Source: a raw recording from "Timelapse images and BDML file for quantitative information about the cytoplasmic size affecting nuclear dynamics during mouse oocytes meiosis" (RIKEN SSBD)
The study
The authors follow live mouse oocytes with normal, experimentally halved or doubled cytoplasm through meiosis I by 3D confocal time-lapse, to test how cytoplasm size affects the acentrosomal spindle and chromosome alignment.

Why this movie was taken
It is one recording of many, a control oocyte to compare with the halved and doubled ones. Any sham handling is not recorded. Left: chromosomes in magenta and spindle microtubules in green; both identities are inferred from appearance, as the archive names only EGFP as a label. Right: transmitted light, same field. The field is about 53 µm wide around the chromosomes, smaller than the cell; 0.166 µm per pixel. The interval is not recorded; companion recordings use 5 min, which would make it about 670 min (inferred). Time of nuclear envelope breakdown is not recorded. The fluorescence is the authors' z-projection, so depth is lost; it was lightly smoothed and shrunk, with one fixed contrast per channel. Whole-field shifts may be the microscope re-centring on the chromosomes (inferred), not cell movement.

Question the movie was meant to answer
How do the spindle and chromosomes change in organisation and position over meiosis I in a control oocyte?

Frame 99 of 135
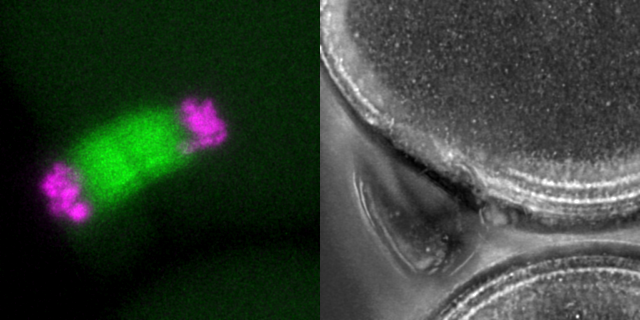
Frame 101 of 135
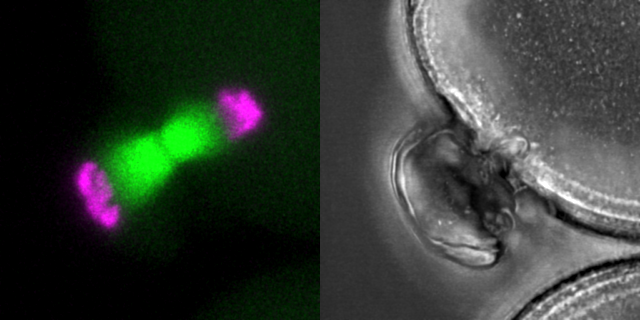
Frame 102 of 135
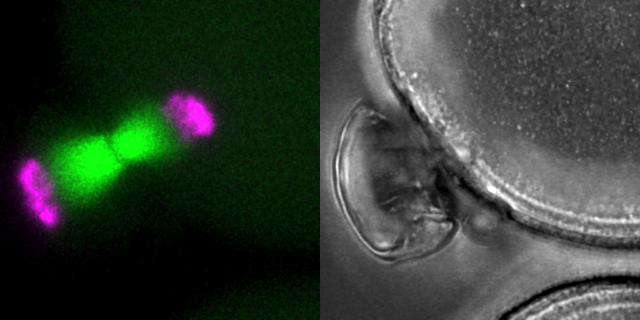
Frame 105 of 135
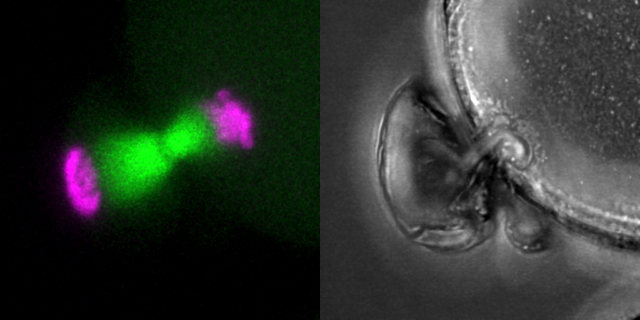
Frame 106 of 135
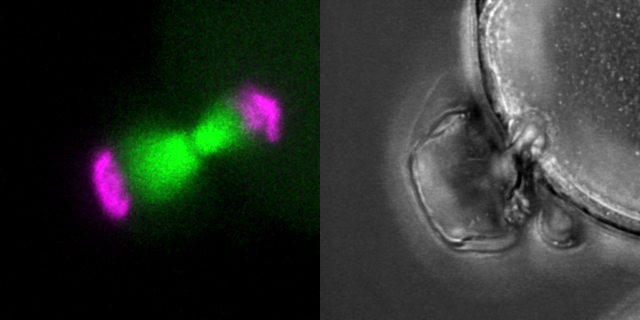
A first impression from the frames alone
Anaphase begins parallel to the cortex, with two competing bulges of which one is abandoned as the spindle swings. Seen: at frame 96 the sets part along an axis roughly parallel to the nearest margin. My notes record a bulge beside each set at frame 97, with a notch facing the midzone. By frame 99 one set lies in a single protrusion and the axis has swung about 40°. Known: paired protrusions with spindle rotation are described for meiosis II eggs (PMC6168559, PMC8448345), and most meiosis I spindles in the first study began anaphase perpendicular to the cortex. Inference: when the spindle stays parallel, either chromosome set may be able to induce a polar body, so meiosis I would also choose a winner by symmetry breaking. The notes mention a second control that bulges twice, which makes a one-off less likely. Zona removal or handling could favour the parallel geometry.

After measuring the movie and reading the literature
Two bulges compete for the first polar body
In two of two control mouse eggs, the surface swelled in two places as the chromosomes parted with the spindle seen lying along the cell edge, and then the spindle swung round and only one swelling went on to become the polar body.

What these movies cannot test comes first: no cortical protein was imaged, depth is lost, and there is no perpendicular-spindle oocyte to compare. The cause of the bulges, and whether either set could have won, are therefore inference.

A mouse oocyte usually sends its first meiotic spindle towards the surface end-on, so one chromosome set is already nearest the cortex when homologues part. In this control it did not look that way. In projection the spindle lay within 4-8° of the local margin at frames 93-96, and the sets at 96 were almost equally far from the edge, 9.9 and 10.3 µm. Its plate was nearly edge-on, with no sign of strong tilt in depth.

One frame later the surface had risen in two places, one beside each set, with a notch opposite the midzone where the margin had been smooth. Both lobes were largely empty of chromosomes in projection. The dimmer right lobe also shows in EGFP at 97-98, so a transmitted-light focal effect does not explain it. By 99 it had gone, the axis had turned 40° in the image, and the left set lay in the remaining protrusion. The reader's observation stands.

The other control shows the same sequence, so 2 of 2 oocytes: two bulges with a notch at 97-99, then a swing from 8° to 42° as one is lost. It is the weaker case. Its plate opens and its spindle shortens in projection before anaphase, which suggests tilt, and its outline is clearly abnormal by measurement at 97 only. The extruded set was the closer one in one oocyte and not in the other. This second oocyte seems to keep its zona, so zona removal is unlikely to be required.

The interpretation is partly supported. In meiosis II two protrusions form, the parallel configuration becomes unstable as the furrow pushes in, and one protrusion retracts (PMC8448345). The simplest account is that meiosis I can follow that course. A shared mechanism is not assured: Cdc42 is needed for the second polar body but reported dispensable for the first (PMC3690527).

The nearest paper, PMC6168559, already describes non-perpendicular meiosis I spindles, their early furrowing, and asymmetric division once one pole anchors. It concludes that the meiosis I spindle does not enter a pre-formed protrusion. What is left as new is the pair of empty bulges, one abandoned. Its figures and the dataset's own paper were not available. I class this as a new case of a known kind.

The deciding test: measure tilt and both chromosome-cortex distances in the z-stacks of all controls, and ask whether paired bulges occur only in parallel ones and how often the closer set is extruded.

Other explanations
1) One broad protrusion split by the midzone furrow, not two chromosome-linked bulges. For: notch at the midzone; PMC6168559 reports early one-sided furrowing with non-perpendicular spindles. Against: in the main movie both lobes rise well beyond the former margin and one then vanishes; in the second the lobes are shallower, so there this is harder to exclude. About 0.2.
2) The winner is fixed by position or axial tilt before 97. For: the closer set wins in the main movie; the second oocyte shows signs of tilt. Against: in the second the winner was not closer at 97-98 in projection, and in the main movie no strong tilt is evident. About 0.4, compatible with the main explanation.
3) Unrelated bleb or focal effect. For: transmitted light is one plane. Against: 2 of 2 oocytes, timed to anaphase, beside each set, also in EGFP in the main movie, no bulge in 16 earlier sampled frames. About 0.05.
4) Zona removal or handling causes the geometry. For: the main oocyte looks zona-free, its polar body lying free. Against: the second appears to keep a shell with the polar body flattened inside. Other handling is not excluded. About 0.15 as a necessary cause.

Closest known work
Nearest: PMC6168559 (opened). Meiosis I mouse oocytes. Same: non-perpendicular spindles at anaphase onset, early one-sided furrowing (n=11), asymmetric division when one pole anchors to the cortex (n=13, Fig. 8f). Differs: describes two empty protrusions only for meiosis II, says it was unknown whether protrusion precedes spindle entry in meiosis I, and concludes that the spindle does not enter a pre-formed protrusion. Paired bulges in meiosis I are absent from the passages read; figures and movies not seen. It also cites earlier claims of a parallel meiosis I spindle rotating after anaphase.
Left as new: paired, largely empty bulges in meiosis I, one of them lost, in 2 of 2 oocytes.
PMC8448345 (opened). Meiosis II: two protrusions, one retracts, furrow-driven rotation, spontaneous symmetry breaking; the extruded cluster tended to be closer (76.4%). Differs: other division.
PMC3179692 (opened). Meiosis II: cap protrusion, one-sided furrow, rotation.
PMC3690527 (opened). Two protrusions in anaphase II; Cdc42 cap over segregated homologs in anaphase I; Cdc42 dispensable for first polar body emission, so the mechanism may differ.
PMC7341875 (opened). Single spindle-moulded protrusion in over 90% of meiosis I controls.

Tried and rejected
Circle fits after frame 98 are biased by the bulges, so image-plane angles are the main measure of the swing. The margin residual detects the second control's bulges only at 97; frames 98-99 there rest on transmitted light. 'The closer set wins' held in 1 of 2 oocytes. The axial tilt proxy favoured a flat spindle in the main movie and went against it in the second. Zona loss as a necessary cause is disfavoured by the second control. A small vesicle near the notch from 99-100, and a sphere there by 108, may be a remnant of the abandoned bulge; continuity was not tracked.

